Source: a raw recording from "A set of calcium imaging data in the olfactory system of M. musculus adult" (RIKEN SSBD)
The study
In vivo two-photon calcium imaging of the adult mouse olfactory system, covering sensory neuron cell bodies, their axon terminals in glomeruli, and mitral/tufted (M/T) cells. The experiments compare activity during nasal airflow (natural breathing, artificial sniffing or continuous flow) and during odors.

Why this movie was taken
It is one of a series of short scans of the dorsal bulb in a living, anesthetized mouse, recording M/T cell dendrites in glomeruli with GCaMP3 (brighter when calcium rises). No odor is listed; sniff times and the airflow condition are unknown. Both panels show the same 509 x 56 µm strip, 0.66 µm per pixel, enlarged 3x. Top: gray fluorescence, fixed contrast, gamma 0.8, lightly smoothed. Bottom: dF/F against the mean of the whole movie, 5 µm Gaussian blur: black no change, red +12%, yellow +32%, white +60% or more, blue -10%, cyan -20%. Because the reference is the movie mean, not a resting baseline, blue means below average. Detector offset is not subtracted; motion and bleaching are not corrected. 120 frames, 0.061 s apart, 0.0 to 7.3 s.

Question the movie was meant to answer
With no odor listed, does the calcium signal of M/T dendrites change over these seconds, and if so where, when and with what time pattern?

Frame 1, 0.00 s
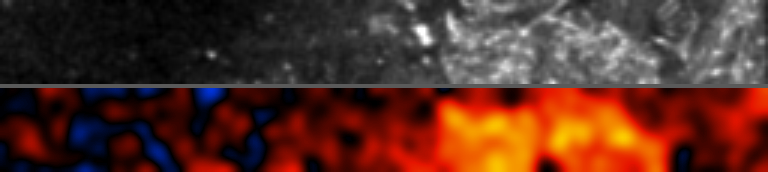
In the olfactory bulb, mitral and tufted cells send apical dendrites into glomeruli, where each tuft receives glutamate from sensory axons that share one odorant receptor. Juxtaglomerular interneurons shape that input, partly by inhibition. In other work, nasal airflow alone can drive this pathway, because many sensory neurons respond to mechanical as well as chemical stimuli, and M/T cells often follow the breathing rhythm. GCaMP3 reports calcium entering these dendrites during synaptic drive and spiking, but its slow decay smooths fast firing. With no odor listed, the scan asks whether the dendrites fluctuate anyway, and whether different glomeruli do so together.

The dendrites already differ in state. Dense, tangled neuropil, about 150 µm across and probably one or two glomerular tufts, sits roughly 20 to 30% above its movie average, in two neighbouring stronger patches. The tuft beyond the dark gap is equally well labelled yet only slightly raised, except at its outer edge, so calcium is not high simply where GCaMP3 is abundant. The sparsely labelled side shows mostly noise. The middle tufts were therefore probably caught during or just after a bout of activity, though early bleaching could add a little elevation, and one frame cannot show whether calcium is rising or falling.

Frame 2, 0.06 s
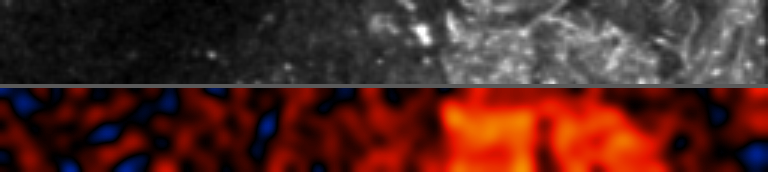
The middle tufts are probably coming down from a bout of activity. Across both patches, dendritic calcium signal slips from roughly 20 to 30% above the movie average to nearer 15 to 25%, while the tufts keep their outline. Both patches dim together, more than the flicker in the sparsely labelled tissue, as expected if synaptic drive has eased and calcium is being pumped out and buffered. A fall of this size in 61 ms is compatible with GCaMP3's decay over hundreds of milliseconds, but one step cannot separate that from a brief dip, bleaching or slight movement.

A narrow, near-average seam now divides the two patches more clearly. It may mark a border between separate tufts, or simply a vessel or slight tissue shift. The tuft beyond the dark gap falls close to its average, with small dips no larger than noise, so its earlier raised edge is weak evidence of activity there.

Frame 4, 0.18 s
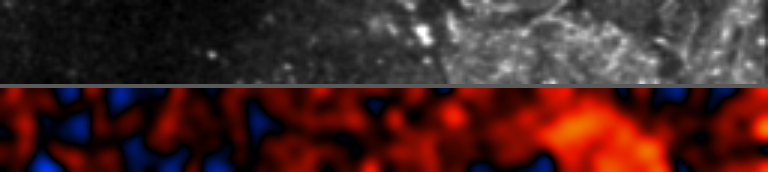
The two middle patches now part company, so they are probably tufts of separate glomeruli, each following its own receptor-specific input and local inhibition. In the patch beside the sparse tissue, dendritic calcium signal drops from about 15 to 20% above average to roughly 5 to 10%, mostly within one 61 ms step, then sags a little further. Its neighbour dips only slightly and is back near 15%. The division falls close to the earlier seam, which favours a border between tufts. The earlier idea of one shared decline therefore no longer holds beyond the first steps.

Bleaching would not spare one patch, and the dendrites keep their pattern and place; the surrounding sparse tissue does not dim with the fall, so a focus shift is a weak explanation. Resting calcium lies somewhere below the movie average, so the fractional fall is smaller than it looks. It would fit a decay of a few tenths of a second, as expected of this indicator (GCaMP3 transients in beating heart cells decay in about 0.2 s, PMC4630588). A pause in synaptic drive is therefore enough; inhibition may help but is not required. The neighbour's partial recovery could mean continuing input, but it is small and brief. The tuft beyond the dark gap changes little.

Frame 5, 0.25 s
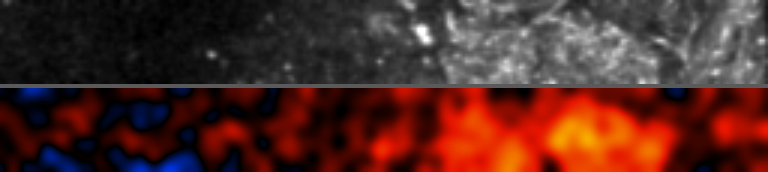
Calcium rises again in both middle tufts, so synaptic drive has probably returned to their mitral and tufted dendrites. The patch beside the sparse tissue climbs most, from about 5 to 10% to roughly 10 to 20% above average in one 61 ms step. Its neighbour, which had stayed high, strengthens more gently to about 15 to 25%. The near-average seam persists, so the patches may still be separate tufts, now rising together. A shared input rhythm, such as airflow, could do this, but sniff times are unknown and one rise is not a rhythm.

The rebound turns the preceding fall into a brief trough: drive paused and resumed before calcium had cleared, rather than stopping for good. A focus shift from heartbeat or breathing should also have changed the labelled tissue around the tuft, which stayed nearly steady, so it is the weaker explanation. Bleaching cannot explain a rise. The tuft beyond the dark gap is only about 5% above average, so most of the renewed drive remains local.

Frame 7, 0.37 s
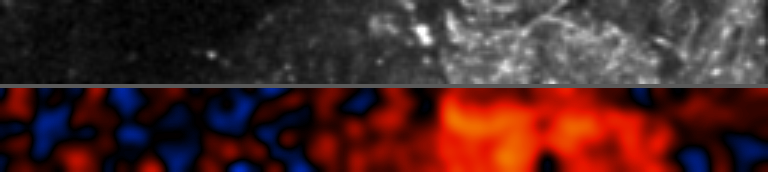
The two middle tufts swap rank, probably because their dendrites receive input or inhibition at slightly different times. In the tuft beside the sparse tissue, dendritic calcium signal climbs one step further, to about 20 to 30% above average, then eases to roughly 15 to 25%. Its neighbour is already falling during that climb and ends near 10 to 20%. In other work, glomeruli differ in when they respond within a sniff, which would give such an offset, but one crossing cannot show a rhythm. Bleaching cannot make one tuft rise while the other falls, though uneven tissue motion could.

Both stay well above average, so the renewed drive is waning rather than gone. The raised signal ends sharply where the dense neuropil meets the sparse tissue, as expected for activity confined to labelled tufts. It briefly spans the seam at mid-depth of the strip, so that border is less certain than I suggested. The tuft beyond the dark gap settles around its average, with changes close to noise.

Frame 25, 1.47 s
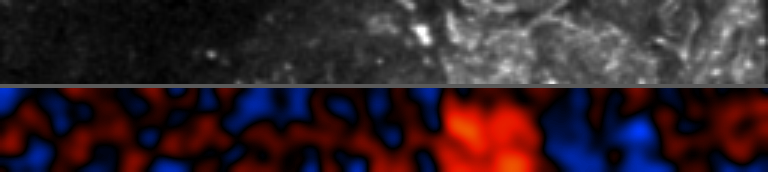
Dendrites beside the sparse tissue receive pulsed drive on a regular beat, while their neighbour's bout has ended. In the first tuft, calcium signal peaks near 0.67, 1.10 and 1.47 s, at roughly 10, 21 and 12% above average, and falls almost to average in the troughs near 0.55, 0.92 and 1.29 s. With the earlier trough at 0.18 s, each cycle lasts about 0.37 s, or 2.7 Hz. The neighbour declines through the first of these cycles, reaches average by about 0.7 s, and then stays within about 5% of it without matching pulses. This strongly favours separate glomeruli, and the sharp edge at the seam supports it.

The beat lies within the 2 to 4 Hz breathing range of anesthetized rodents (PMC7378796), where many tufted and some mitral cells lock to the sniff without odor. Airflow-paced input is therefore the best guess, though no sniff record confirms it. Each fall takes about 0.2 s, compatible with GCaMP3's decay if resting calcium lies below the movie average. Tissue motion tied to breathing would share the rate, but it should not stop at the border between adjoining tufts. The tuft beyond the dark gap stays near average.

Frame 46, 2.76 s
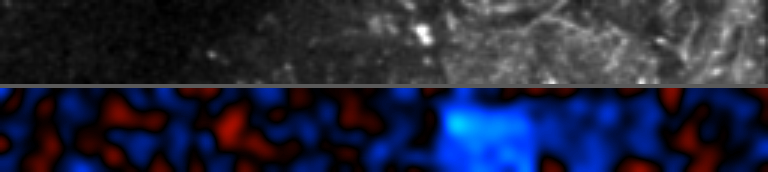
Dendrites in the tuft beside the sparse tissue lose much of their sustained drive while the beat goes on. Between pulses their calcium signal sinks from about 4% below the movie average at 1.66 s to 8% below at 2.09 and 2.45 s and 13% below at 2.76 s. Pulses still rise out of these troughs, to about 10% above average at 1.78 s and 5% above at 2.21 s, but only to about 3% below at 2.58 s. That last pulse is small yet several times the fluctuation of the sparse tissue, and it keeps the earlier spacing. Tonic input, and briefly phasic input, therefore weakens; inhibition may contribute but is not required. Bleaching would not single out one tuft.

A compact, bright structure about 10 µm across at the base of the seam brightens abruptly near 1.78 s and fades over about 1 s, and a second at the neighbour's far edge follows near 2.4 s. They are probably single cells or thick dendrites with their own bursts, since neither follows the 0.37 s beat.

The tuft beyond the dark gap dips about 5 to 7% below average near 1.9 to 2.1 s, rises to roughly 5 to 10% above it by 2.45 to 2.51 s, and is back by 2.70 s, probably a small bout of its own. The middle neighbour stays within about 5% of average.

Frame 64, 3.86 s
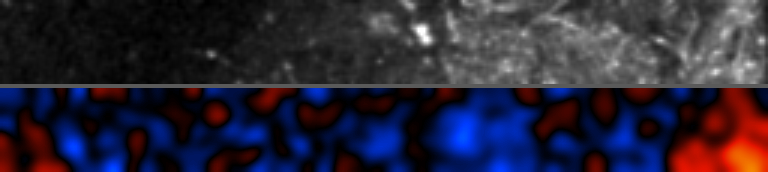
The dendrites beside the sparse tissue keep their beat, and those beyond the dark gap begin a slower bout. The first tuft's calcium signal peaks at about 3, 7 and 8% above average at 2.94, 3.25 and 3.62 s, and falls to 6 to 8% below it at 3.13, 3.50 and 3.86 s. These are as deep as many earlier pulses and keep nearly the same 0.31 to 0.37 s spacing, so the tuft had not fallen quiet: its phasic drive recovers while its sustained calcium stays low.

The far tuft behaves differently. Its outer part lies about 5 to 7% below average from 3.0 to 3.4 s, climbs over some 0.4 s, and reaches roughly 10 to 20% above average by 3.86 s without following the beat. It spans more than one of the first tuft's cycles, so the two are better read as independently driven than as one sequence at successive sniff phases. Slower release from inhibition or a sustained sensory input could produce it. The raised outer edge at 0.00 s may have been real activity there.

The middle neighbour drifts from about 5% above average at 2.94 s to 7% below at 3.43 s, then partly recovers, with no matching pulses. Bleaching cannot cause the rises; local tissue motion could still add to the first tuft's swings.

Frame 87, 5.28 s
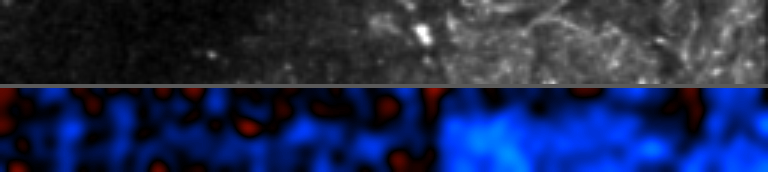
Drive still reaches the dendrites beside the sparse tissue in pulses, but their calcium again sinks to a lower baseline. Peaks come at 3.99, 4.36, 4.78 and 5.09 s, at about 8, 2, -2 and 3% relative to average, and the troughs deepen from about 3% below at 4.17 s to 11 to 12% below at 4.54, 4.91 and 5.28 s. The intervals of 0.31 to 0.43 s keep the mean near 0.37 s, or about 2.7 Hz, strengthening the guess of breathing-paced input, though breathing-linked tissue motion would share that rate.

The middle neighbour lifts slightly above average at 3.99 s, then sinks to about 5 to 9% below from 4.5 s onward without clear pulses. That argues against motion of the whole field and suggests that its drive is withdrawn.

The tuft beyond the dark gap stays high to about 3.93 s, is near average by 4.11 s, makes a smaller bout of roughly 5 to 7% at 4.5 to 4.7 s, and then falls to about 10% below at 5.21 s. Its slow rises and falls do not share the first tuft's beat. By 5.28 s all three tufts are low, and the sparse tissue is also about 2% down, so a small shared loss, perhaps from focus or motion, adds to weaker sustained activity. Gradual bleaching would have dimmed the sparse tissue steadily, which it does not.

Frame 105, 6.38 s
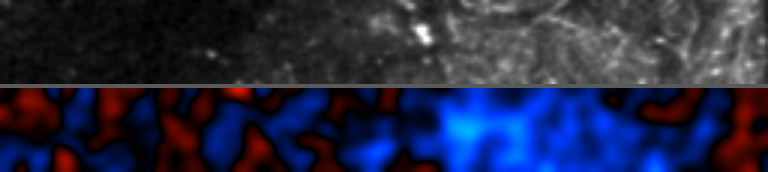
The middle neighbour bursts back into activity after its long low, while the dendrites beside the sparse tissue keep their own beat. The neighbour's calcium signal climbs from about 8% below average at 5.34 s to 10% above by 5.46 to 5.52 s, across the whole tuft, then fades to average by about 5.9 s and to 6 or 7% below by 6.3 s. Such a rise within about 0.12 s suggests that its many M/T dendrites were driven together, by a renewed sensory volley or release from inhibition; the movie cannot separate these. The fade over a few tenths of a second fits calcium clearance seen through GCaMP3.

The first tuft pulses from a low baseline, peaking close to average at 5.40 and 5.77 s and about 4% below at 6.13 s, with troughs near 13% below at 5.64, 6.01 and 6.32 s. The last pulse is somewhat smaller, but the roughly 0.37 s timing persists. Its troughs beside the active neighbour could hint at lateral inhibition, yet they follow the beat it already had.

The tuft beyond the dark gap also rises, to about 10% above average at 5.70 s in its outer part, dips about 5% below near 6.2 s, and is slightly raised again at 6.38 s. Its low at 5.28 s was therefore temporary, and bleaching cannot explain these recoveries.

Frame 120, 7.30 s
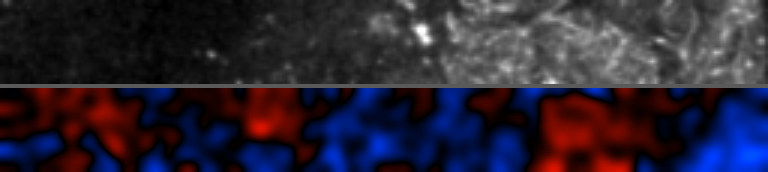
Dendrites beside the sparse tissue regain strong pulses, and the middle neighbour then starts another bout of its own, so their glomeruli probably receive separately timed drive. The first tuft's calcium signal leaps from about 12% below average at 6.38 s to 7% above at 6.50 s, falls to 6% below at 6.69 s, peaks at 9% above at 6.87 s, and sinks to about 8% below at 7.05 to 7.12 s before a small rise at 7.24 s. The spacing remains about 0.37 s. Its pulses were therefore not steadily shrinking: phasic drive persists although sustained calcium is lower than at the start.

The neighbour lies about 7% below average at 6.44 s, returns to it by 6.56 s, and climbs to roughly 10% above by 7.12 to 7.18 s, easing to about 5% by 7.30 s. This coincides with a trough in the first tuft, but that trough belongs to its regular beat, so different input timing is enough and lateral inhibition is not needed. Bleaching cannot cause so late a rise. The far tuft's outer part is about 5% above average near 6.6 s and ends about 8% below.

With no odor listed, then, M/T dendrites do fluctuate, tuft by tuft, and one tuft does so at a breathing-like rate. Airflow pacing remains unproven without a sniff record.

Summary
Olfactory sensory axons drive M/T dendrites in glomeruli, where local interneurons shape the response; GCaMP3 reports the resulting dendritic calcium. Three neighbouring regions of dense dendrites follow different time courses here. Both middle tufts began about 20% above the movie average. The tuft beside the sparse tissue then pulsed through the whole movie: 20 peaks from 0.31 to 7.24 s, 0.36 ± 0.04 s apart (about 2.7 Hz), while its average level fell from clearly raised in the first 1.5 s to slightly below average later. The neighbour fell to average by about 0.7 s, sank to 5 to 9% below between 4.5 and 5.3 s, jumped to 10% above at about 5.5 s, faded by 5.9 s, and rose again near 7.15 s. The far tuft had slower bouts of its own, near 2.5, 3.9, 4.6, 5.7 and 6.6 s. Two compact structures at tuft edges, probably single cells or thick dendrites, brightened from about 1.8 and 2.4 s for up to about a second.

The pulsing area is about 65 µm wide and the neighbour about 85 µm, close to the median mouse glomerulus of 78 µm (PMC12686850), so each is probably one glomerulus. Separately timed synaptic drive probably explains the patterns. Sparse tissue was also about 2% low at 5.28 s, so motion or focus may add slightly to that shared low.

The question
Partly answered. The calcium signal does change with no odor listed, mainly in dense dendritic tufts. The frame at 0.00 s shows both middle tufts high; 1.47 s shows one high beside a neighbour near average; 5.52 s shows the reverse. The time pattern is regular pulses in one tuft, occasional bouts lasting about half a second in the next, and irregular slower changes in the far one. The pulse rate falls in the 2 to 4 Hz breathing range of anesthetized rodents, and in other work many tufted and some mitral cells lock to the sniff without odor (PMC7378796). Without sniff and airflow records, the movie cannot show that breathing drives them.

Motion is a limit but not a sufficient explanation. The tissue slips sideways by less than about 0.3 µm, partly in step with the pulses. Companion scans show a similar 2.7 to 2.9 Hz rhythm, in two of them in dim tissue too. Here, however, the pulses stop sharply at one tuft's borders; the adjoining tuft shows only about a sixth of the swing, and surrounding tissue little. Movement in depth was not measured. The movie-mean reference and unsubtracted detector offset leave resting calcium and exact amplitudes uncertain.

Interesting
1. Adjacent tufts have different time patterns: a steady beat in one, sparse bouts in the other. Their glomeruli may differ in airflow sensitivity or inhibition; in other work about half of glomeruli respond to airflow, to different degrees (cited in PMC13116878). I am confident of the difference, not its cause. Record respiration, vary artificial sniff rate, and image sensory terminals in the same glomeruli.

2. The neighbour's calcium rises from its lowest stretch to well above average in about two frames near 5.4 s, then fades over about 0.4 s. This could be a synchronized M/T burst, perhaps following release from inhibition. The rise is clear; the mechanism is a guess. Use faster imaging with M/T recordings, block inhibition locally, and add a calcium-insensitive reference label to exclude focus shifts.

3. The first tuft's sustained signal falls by more than 10 percentage points while its pulses stay nearly as large at the end as at the start, apart from brief weak ones near 2.6 and 6.1 s. Tonic drive may decline separately from phasic drive, through adaptation or inhibition. Sparse tissue dims only by a few percent, mostly in the first second, so bleaching is unlikely to explain most of the fall, but confidence is moderate because the scan is short. Repeat longer scans with bleaching correction, comparing continuous flow with sniffing.

